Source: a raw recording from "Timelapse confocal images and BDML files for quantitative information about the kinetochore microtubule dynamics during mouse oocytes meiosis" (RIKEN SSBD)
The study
The authors examine how Aurora B/C kinase and the phosphatase PP2A-B56 regulate kinetochore-microtubule attachment during meiosis I in live mouse oocytes. The archive tags it 'mitotic cell cycle', but this is meiosis.

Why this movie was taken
It belongs to a series following PP2A-B56epsilon, a regulatory subunit of PP2A, in oocytes in control medium or in monastrol, an Eg5 (kinesin-5) inhibitor. This one is in control medium. The oocyte expresses 3mEGFP-PP2A-B56epsilon and H2B-mCherry. Three panels show the same 30 µm field around the chromosomes, not the whole oocyte: left, H2B-mCherry (chromosomes, red) and PP2A-B56epsilon (green); middle, PP2A-B56epsilon alone (grey); right, transmitted light. Channels were identified by appearance. Microtubules and kinetochores have no separate marker. 44 z-projected frames, about 15 min apart according to the archive, cover about 10 h 48 min; no clock is printed. The field seems to be re-centred on the chromosomes, so whole-field shifts are not chromosome movement. Contrast is fixed, without bleaching correction; the green signal is very weak and strongly stretched, so its fine grain is noise. The recording was not selected for what it shows.

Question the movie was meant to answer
Where is PP2A-B56epsilon relative to the chromosomes during meiotic maturation in control medium, and does its distribution or intensity change over time?

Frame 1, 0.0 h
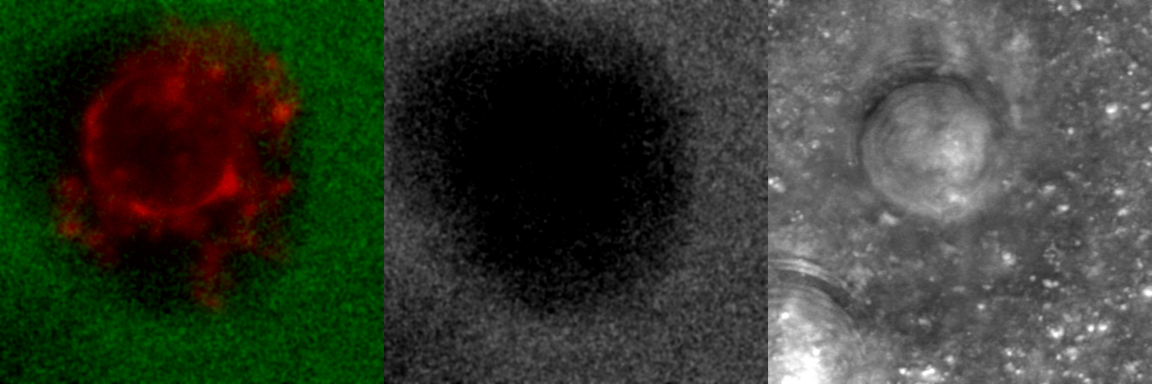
This is a fully grown mouse oocyte still arrested in prophase I, with its nucleus (the germinal vesicle) intact. H2B-mCherry marks the homologous chromosomes, already recombined and held in pairs by chiasmata and sister cohesion. Chromatin wraps the large nucleolus as a partial rim with brighter clumps, and further strands and patches extend into the nucleoplasm; transmitted light shows the nucleolus as a smooth sphere about 10 µm wide. This resembles the surrounded-nucleolus arrangement that, in other work, accompanies transcriptional silencing and meiotic competence.

3mEGFP-PP2A-B56epsilon fills the cytoplasm but is almost absent from a round zone about 23 µm across that encloses the chromatin. The nuclear envelope is therefore probably still a working barrier, and the phosphatase has little access to the chromosomes.

When CDK1 activates, the envelope normally breaks down, chromosomes condense, and a spindle self-organises from many microtubule-organising centres without centrioles. Aurora B/C destabilises kinetochore-microtubule attachments by phosphorylating kinetochore proteins; PP2A-B56 counteracts this and helps stabilise them. The movie asks whether this subunit accumulates at chromosomes as meiosis I proceeds with Eg5 uninhibited. Without a kinetochore marker, punctate signal on the chromosomes could only suggest kinetochore or centromere binding.

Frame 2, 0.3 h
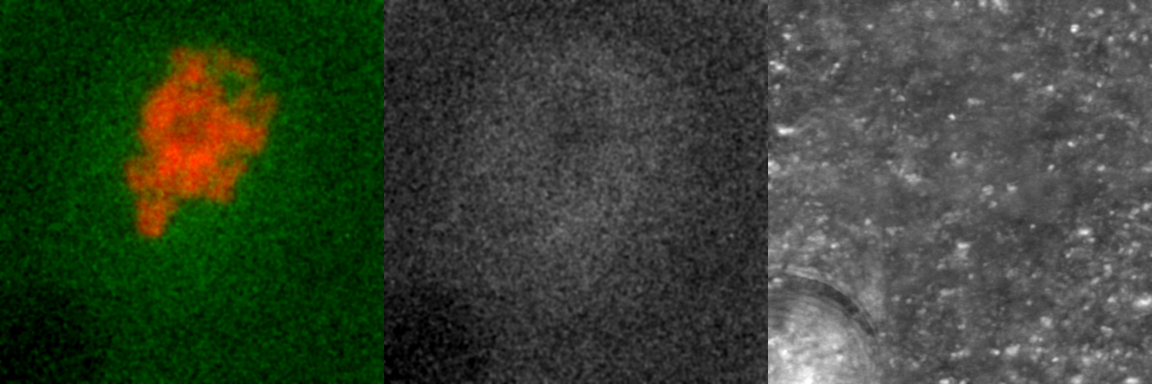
The oocyte has resumed meiosis: within one frame interval its nuclear envelope has broken down, and 3mEGFP-PP2A-B56epsilon now fills the region that excluded it before. This supports the earlier reading that the envelope was a barrier. The nucleolus has also disappeared, leaving no smooth sphere in transmitted light. CDK1 activation probably drives both changes by phosphorylating lamins, nuclear pore proteins and nucleolar components.

The chromatin has drawn in from a shell and strands about 20 µm across to a lumpy cluster of roughly 12 by 15 µm with brighter H2B-mCherry, as expected if condensin compacts the bivalents while they gather. Individual bivalents cannot yet be told apart.

The phosphatase can now reach the chromosomes, but it forms no puncta or chromosome-shaped signal. Instead it makes a diffuse halo around the cluster, about one and a half times as strong as the cytoplasm 10 µm away, perhaps because this former nuclear region holds few organelles, or because some binds the forming spindle.

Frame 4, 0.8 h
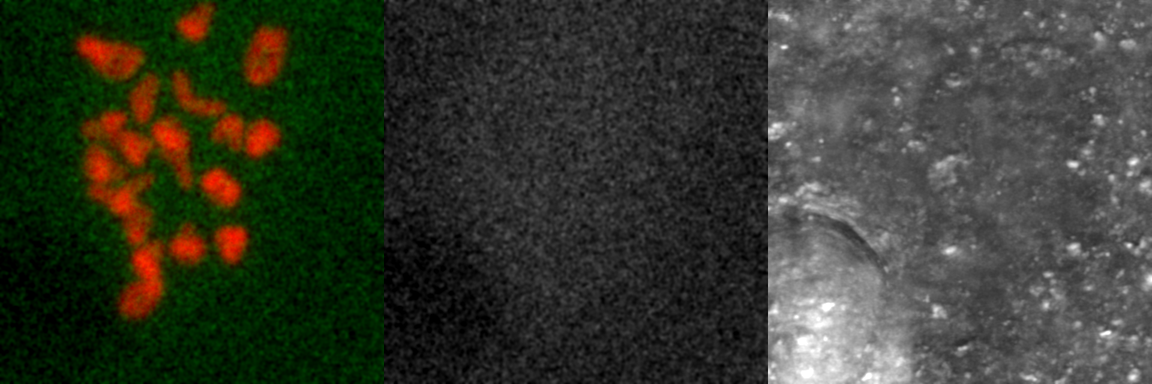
The chromosomes are now individualising into bivalents and dispersing. By 0.5 h the cluster had opened into lumps with one bivalent already apart; now roughly 18-20 compact bodies, some overlapping, are spread over about 16 by 25 µm, near the 20 bivalents expected in mouse. Condensin and topoisomerase II probably complete the compaction and resolve entanglements. An open-centred bivalent fits homologues joined by chiasmata near both ends, and the rods fit one crossover.

The outward spread probably reflects motors and growing microtubules pushing chromosome arms. In other mouse oocyte work, chromosomes move to the surface of an early microtubule ball before forming a belt, with stable end-on attachments coming hours later. No belt or plate is visible here.

3mEGFP-PP2A-B56epsilon remains diffuse, without convincing puncta on the bivalents. It dimmed mostly by 0.5 h, through bleaching, dilution or loss. Its halo lost about half of its excess over the cytoplasm by then but persists at 0.8 h, so an organelle-poor zone or weak spindle binding both remain possible.

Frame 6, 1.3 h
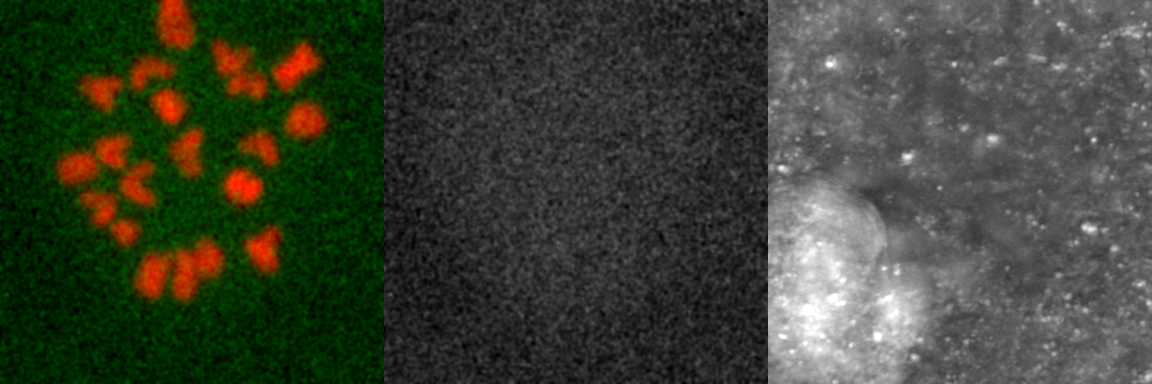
The bivalents have finished separating and now appear as about 20 compact bodies, the full complement expected in mouse. Most of the change came by 1.0 h: the chain of touching bivalents on one side came apart, and the group broadened from about 16 to 20 µm across. Their relative positions then changed much less. They are more evenly spaced, with many around the outside and others projecting across the middle, which fits bivalents on the surface of an early microtubule ball, although microtubules are unlabelled. Lateral contacts and motor-driven pushing of the arms could space them this way; no belt or plate has formed.

Several slender, extended bivalents have become short rods, V shapes or hearts, suggesting continued condensin-driven shortening, though rotation in projection could contribute.

3mEGFP-PP2A-B56epsilon stays weak and diffuse with no puncta, so dispersal brings no visible recruitment. Its low signal beside the chromosomes at 0.8 h lay over a rounded body in transmitted light, perhaps a vacuole or oil droplet, and therefore probably reflects excluded cytoplasm.

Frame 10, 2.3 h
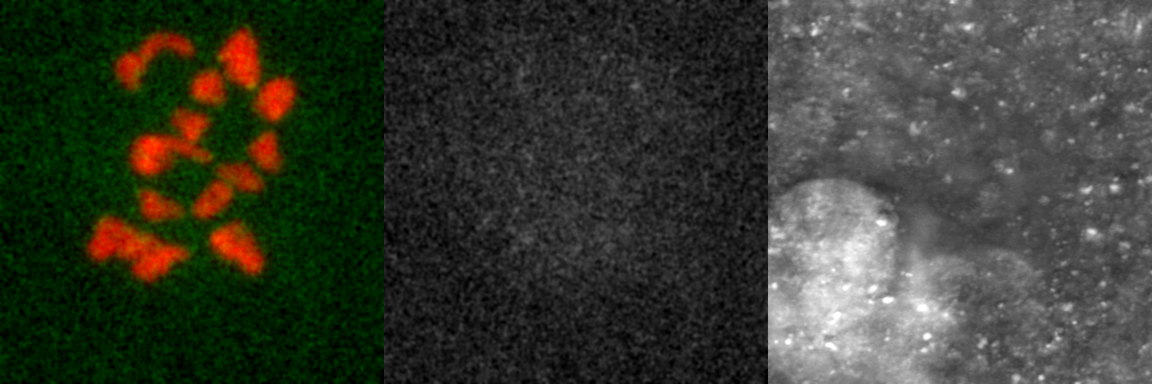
The bivalents have started to gather in, probably as the microtubule ball reorganises toward a bipolar spindle. Until 2.0 h they stayed spread over about 21-22 µm while neighbours shifted and overlapped. By 2.3 h the group had narrowed to about 16 µm across and 20 µm long, still with open gaps and no plate. Only about 14 bodies now separate cleanly, which fits bivalents lying side by side or in projection, not chromosome loss. This could be the start of belt formation as motors slide chromosomes along microtubules, but a tilted ring seen in projection could look similar.

Several bivalents now look wedge-shaped or taper to a point. Microtubule pulling at centromeres could stretch them this way, but so could rotation.

3mEGFP-PP2A-B56epsilon is still barely above noise. At 2.3 h a few faint specks lie near chromosome edges within a weak central haze, possibly the first kinetochore or centromere recruitment. One frame cannot establish that; the specks need to persist and move with the bivalents.

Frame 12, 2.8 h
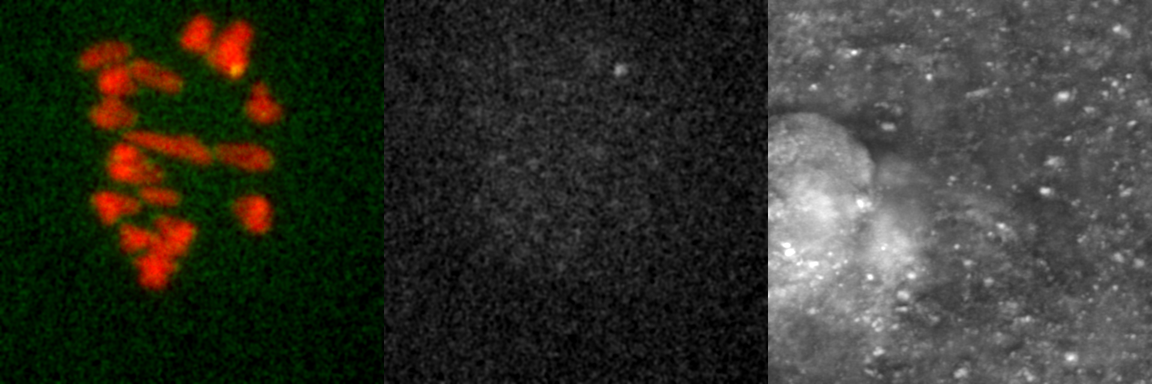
The bivalents are rearranging within the same outline rather than gathering further, so the inward movement at 2.3 h has paused. The group stays about 16 µm wide and 20-21 µm long, but most bivalents now lie along two sides of an open centre, like a ring seen obliquely. About 16-17 bodies separate, supporting the earlier view that the lower count reflected overlap.

Several bivalents have become slender rods lying roughly parallel, across the group's long axis; one measures nearly 7 µm, unless it is two end to end. Opposing microtubule pulls on homologous centromeres could stretch and align them along an emerging spindle axis, while chiasmata hold them together. Rotation could mimic this, and no plate has formed.

One 3mEGFP-PP2A-B56epsilon spot has brightened over three frames while following the tip of the same bivalent, but the other specks did not persist. General kinetochore recruitment should mark many bivalents, so this may be an aggregate, a microtubule-organising centre or one unusual centromere.

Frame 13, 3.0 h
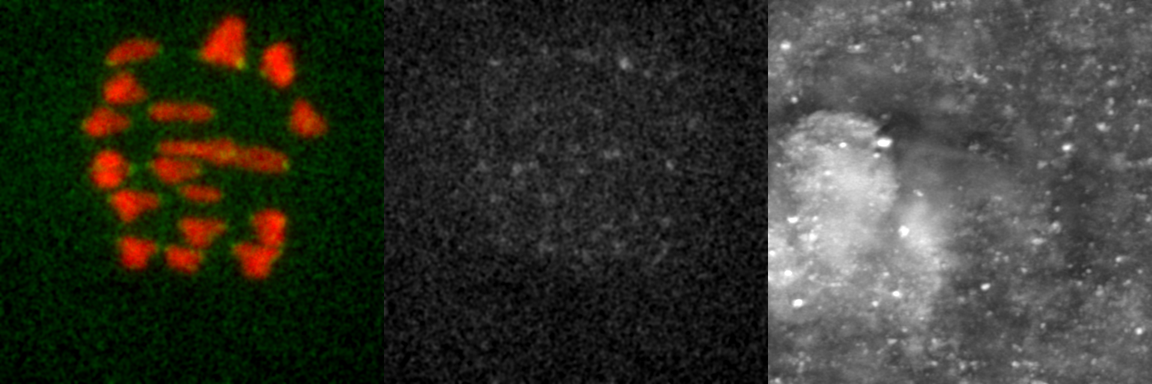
3mEGFP-PP2A-B56epsilon now appears to be concentrating at the ends of many bivalents. Faint puncta scatter across the chromosome group but not the surrounding cytoplasm, and several sit on rod tips or bivalent edges. Mouse chromosomes carry their centromeres near one end, so this pattern fits loading at kinetochores or pericentromeres, probably through BubR1 or shugoshin, which recruit PP2A-B56 in other work. There it would counter Aurora B/C phosphorylation and favour stable attachment, or protect centromeric cohesin. The spots are close to noise and unevenly detected, so they still need to persist.

The isolated spot at 2.8 h stays on its bivalent's tip but is no longer alone, which makes a centromere more likely than an aggregate.

The bivalents have spread from about 16 to 19 µm across and show about 18 bodies, many around the outside, with parallel rods crossing the middle. Opposing microtubule pulls probably align these rods along an emerging spindle axis, but no plate has formed.

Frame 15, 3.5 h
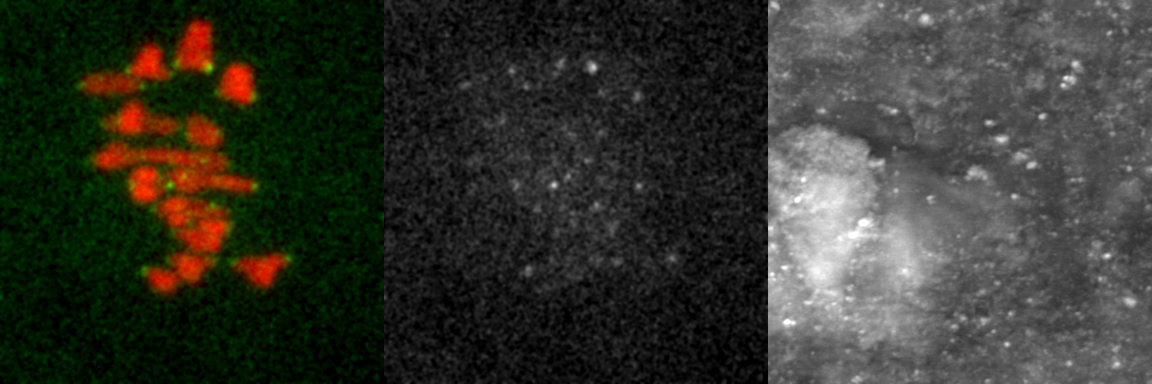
The bivalents are gathering into a belt, probably around the middle of a spindle that is becoming bipolar. By 3.3 h the open ring had closed into a band, which is now about 14 µm wide apart from one lagging bivalent, while its length stays near 21 µm. The parallel rods span the short way, so the spindle axis probably runs along them. A ring turning toward edge-on would also narrow, but the neighbours' rearrangement suggests real movement too.

3mEGFP-PP2A-B56epsilon puncta have persisted and sharpened, and they stay with the bivalents, strengthening the case for centromere or kinetochore loading. The triangular bivalent carrying the first bright spot now has a fainter one at its other base corner; others also have marked corners or rod tips. Such pairs lie roughly along the rods' direction, as expected if homologous centromeres are pulled toward opposite poles. Recruitment probably helps stabilise these attachments, although spot brightness varies and attachment itself is not visible.

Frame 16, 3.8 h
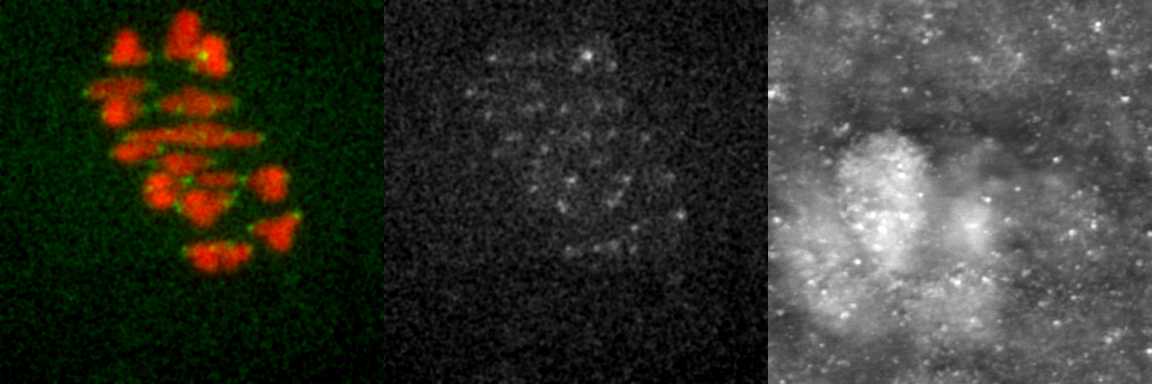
The bivalents are stretching across a loose prometaphase belt, and 3mEGFP-PP2A-B56epsilon is now enriched at many of their ends. The puncta are more numerous and clearer than at 3.5 h. Several rods and the compact bivalent at one end of the belt carry spots at or near both ends, along the shared rod direction. This strengthens the centromere or kinetochore reading and fits homologous centromeres being pulled toward opposite poles while chiasmata resist. Bi-orientation remains an inference, because microtubules are unlabelled.

The belt has not tightened into a plate. It is still about 20-21 µm long and now slants, with two bivalents off to one side. Along the rods it still spans about 16 µm, so the slant widens only its outline and the bivalents are no more scattered along the probable spindle axis. Spindle rotation or sliding of individual bivalents could cause the slant.

More phosphatase at centromeres could offset Aurora B/C as attachments mature, or help protect pericentromeric cohesin; localisation alone cannot separate these roles. The first bright spot remains the strongest, so loading, or its detection, is still uneven.

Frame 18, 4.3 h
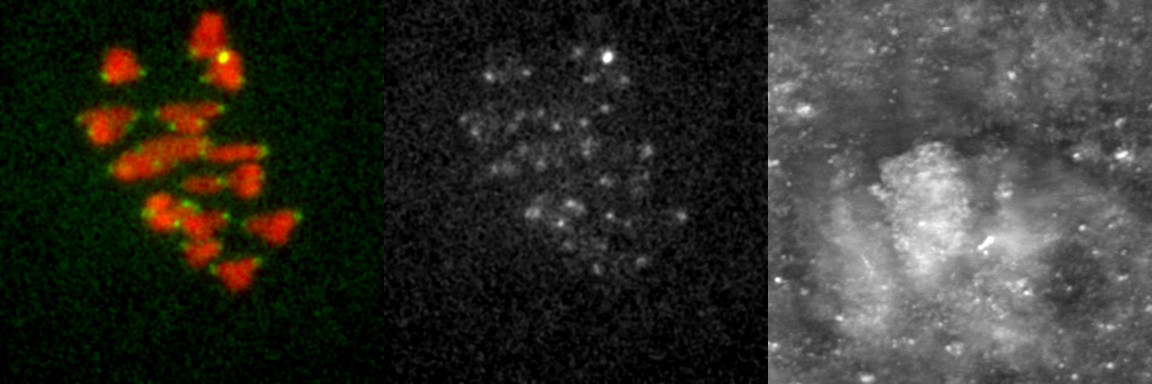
PP2A-B56epsilon is accumulating further at the bivalent ends, while the belt still has not tightened into a plate. The 3mEGFP puncta stand about a quarter higher above their surroundings than at 3.8 h, and bleaching cannot explain that increase. Several triangular bivalents now carry a spot at each of two opposite corners, about 3-6 µm apart, roughly along the shared rod direction. This fits homologous centromeres pulled toward opposite poles while chiasmata hold the arms together. A fainter layer of the phosphatase is also building over the bivalents' chromatin, away from the spots.

The bivalents remain mobile: the end-to-end rods near mid-belt have shifted and one now separates cleanly, while others repacked below them. The belt remains about 21 µm long and 17 µm wide, so congression is incomplete.

The spindle may be starting to migrate: cytoplasmic granules and a large bright inclusion, which had kept their place across the spindle's short axis for over two hours, slip past the chromosomes by about 3 µm along the rod direction. In other mouse oocytes, Formin-2 actin drives this movement (PMC6959240).

The brightest spot now overlaps two neighbouring bivalents, so this view alone cannot assign it.

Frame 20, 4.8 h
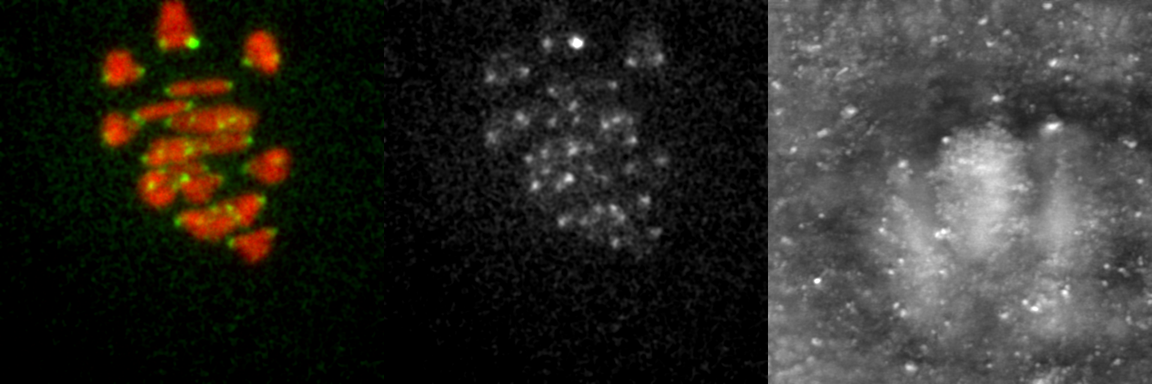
The bivalents are still shifting in a loose belt, probably on an elongating bipolar spindle, and have not formed a plate. The belt is slightly narrower along the shared rod direction, from about 17 to 15 µm, while its length stays near 20-21 µm; so small a change may be one or two bivalents moving. Mid-belt bivalents have packed together, and two slender rods, about 4-5 µm long with 3mEGFP-PP2A-B56epsilon at both ends, now separate clearly. Opposite pulls on homologous centromeres, resisted by chiasmata, would explain this shape. Several bivalents still sit apart at the belt's edges.

The phosphatase puncta are about a quarter brighter than at 4.3 h, and the weaker layer over the chromatin has also grown, so recruitment continues. The sharp rise at 4.5 h and the sudden darkening of the cytoplasm at 4.8 h are partly illumination changes and do not report protein.

Granules and the bright inclusion have slipped another 3 µm or so past the chromosomes in the same direction, as expected of a spindle migrating through the cytoplasm.

The brightest spot lies at a base corner of the end bivalent, opposite a fainter partner. A centromere is likely, though its unusual brightness remains unexplained.

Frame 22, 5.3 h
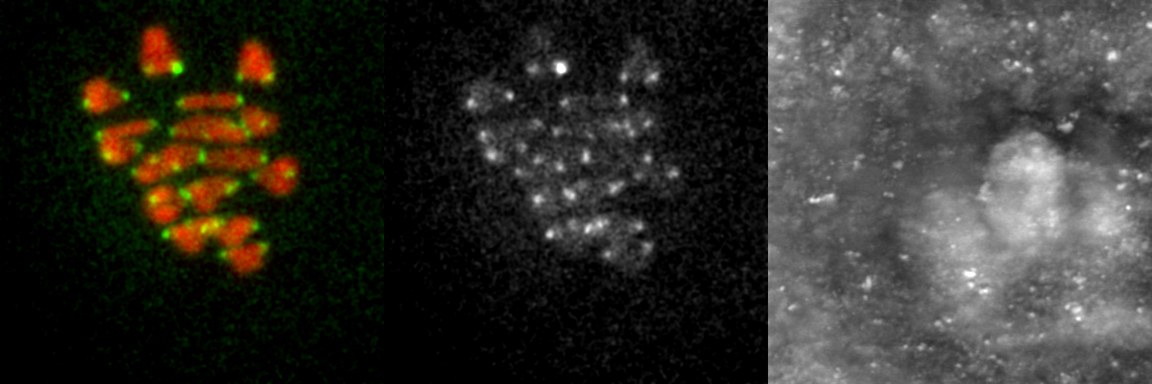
The bivalents are still jostling in prometaphase, but more now show stretched, two-ended shapes with 3mEGFP-PP2A-B56epsilon at opposite ends. Mid-belt neighbours that overlapped at 4.8 h repacked by 5.0 h and now lie in roughly parallel rows, two of them nearly end to end. The clearest slender rod still has its spots about 5 µm apart, as expected if opposing pulls on homologous centromeres are balanced by chiasmata; bi-orientation remains an inference.

The belt is again about 16-17 µm wide and 19-20 µm long, so its narrowing at 4.8 h was not sustained congression. The spindle as a whole keeps moving: the cytoplasm slips past the chromosomes by about 3 µm in the same direction as before.

The two outlying bivalents at one end keep both spots on their belt-facing side, with chromatin pointing outward. Their centromeres probably engage microtubules at the spindle surface while their arms are pushed out.

The phosphatase puncta are about a quarter brighter than at 4.8 h, so centromeric loading is still continuing. The bodies of these outlying bivalents also stand out faintly in the PP2A-B56epsilon signal, showing a weaker pool over chromatin well away from the spots. The unusually bright spot stays at its same base corner, further supporting a centromere.

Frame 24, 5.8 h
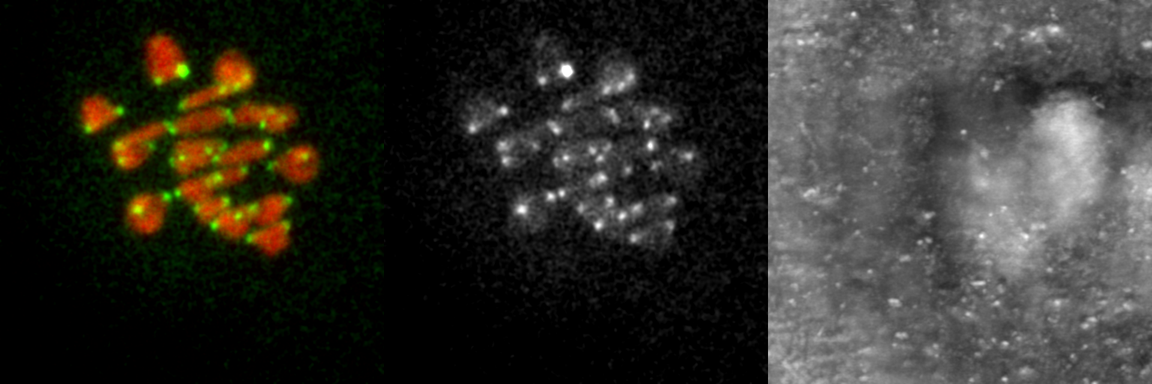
The spindle is still holding the bivalents in a mobile prometaphase belt, stretched but not yet centred on a common equator. One outlying bivalent moves in against a slender rod, while a round bivalent on one flank separates from its mid-belt neighbour, mostly by 5.5 h. The rods tilt together, so spindle rotation contributes to the changed outline: measured with the rods, the belt is still about 19-20 µm long and has broadened only from about 16 to 17-18 µm.

Separation of the round bivalent resolves the 3mEGFP-PP2A-B56epsilon signal between the two into facing spots, one on each. Similar close spots lie where other rods meet end to end. These probably mark centromeres of different bivalents staggered along the spindle, suggesting that stretching by opposing pulls can precede alignment.

The puncta stay with the bivalents and gain a little more signal, reaching about three times their contrast at 3.0 h. The weaker layer over the chromatin keeps growing too. PP2A-B56epsilon is therefore still concentrating on bivalents before they align, where it could stabilise attachments or protect cohesion. The cytoplasm has slipped about 2 µm farther past the chromosomes, so migration probably continues while congression is incomplete.

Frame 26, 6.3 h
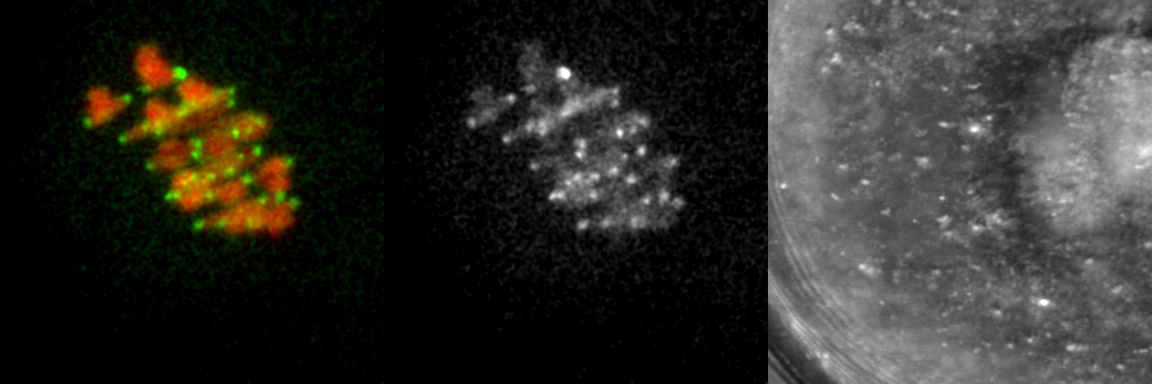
The spindle is drawing the bivalents into a more compact belt, the clearest congression so far. The belt still spanned about 16-17 µm along the rod direction at 6.0 h. By 6.3 h it had shrunk to roughly 13 µm, including the outlier at one end, and the round flank bivalent no longer stands apart. Many rods lie parallel with 3mEGFP-PP2A-B56epsilon at the two belt faces, as expected if homologous centromeres face opposite poles. Spots persisting mid-belt show that some bivalents remain staggered. One frame cannot exclude another fluctuation.

PP2A-B56epsilon stays at the probable centromeres. It also forms faint streaks along several rods, part of the chromatin-wide layer that has been growing for hours while H2B-mCherry slowly faded; it could bind the arm axes, although crowding of bivalents adds to the streaks here.

The oocyte edge now enters view, about 17 µm from the belt's centre along the inferred spindle axis. The bright inclusion, which lay on this side of the chromosomes at 3.5 h, is now on the opposite side, almost 20 µm from its earlier relative position. Together these fit spindle migration toward the cortex, if the transmitted-light panel is registered with fluorescence.

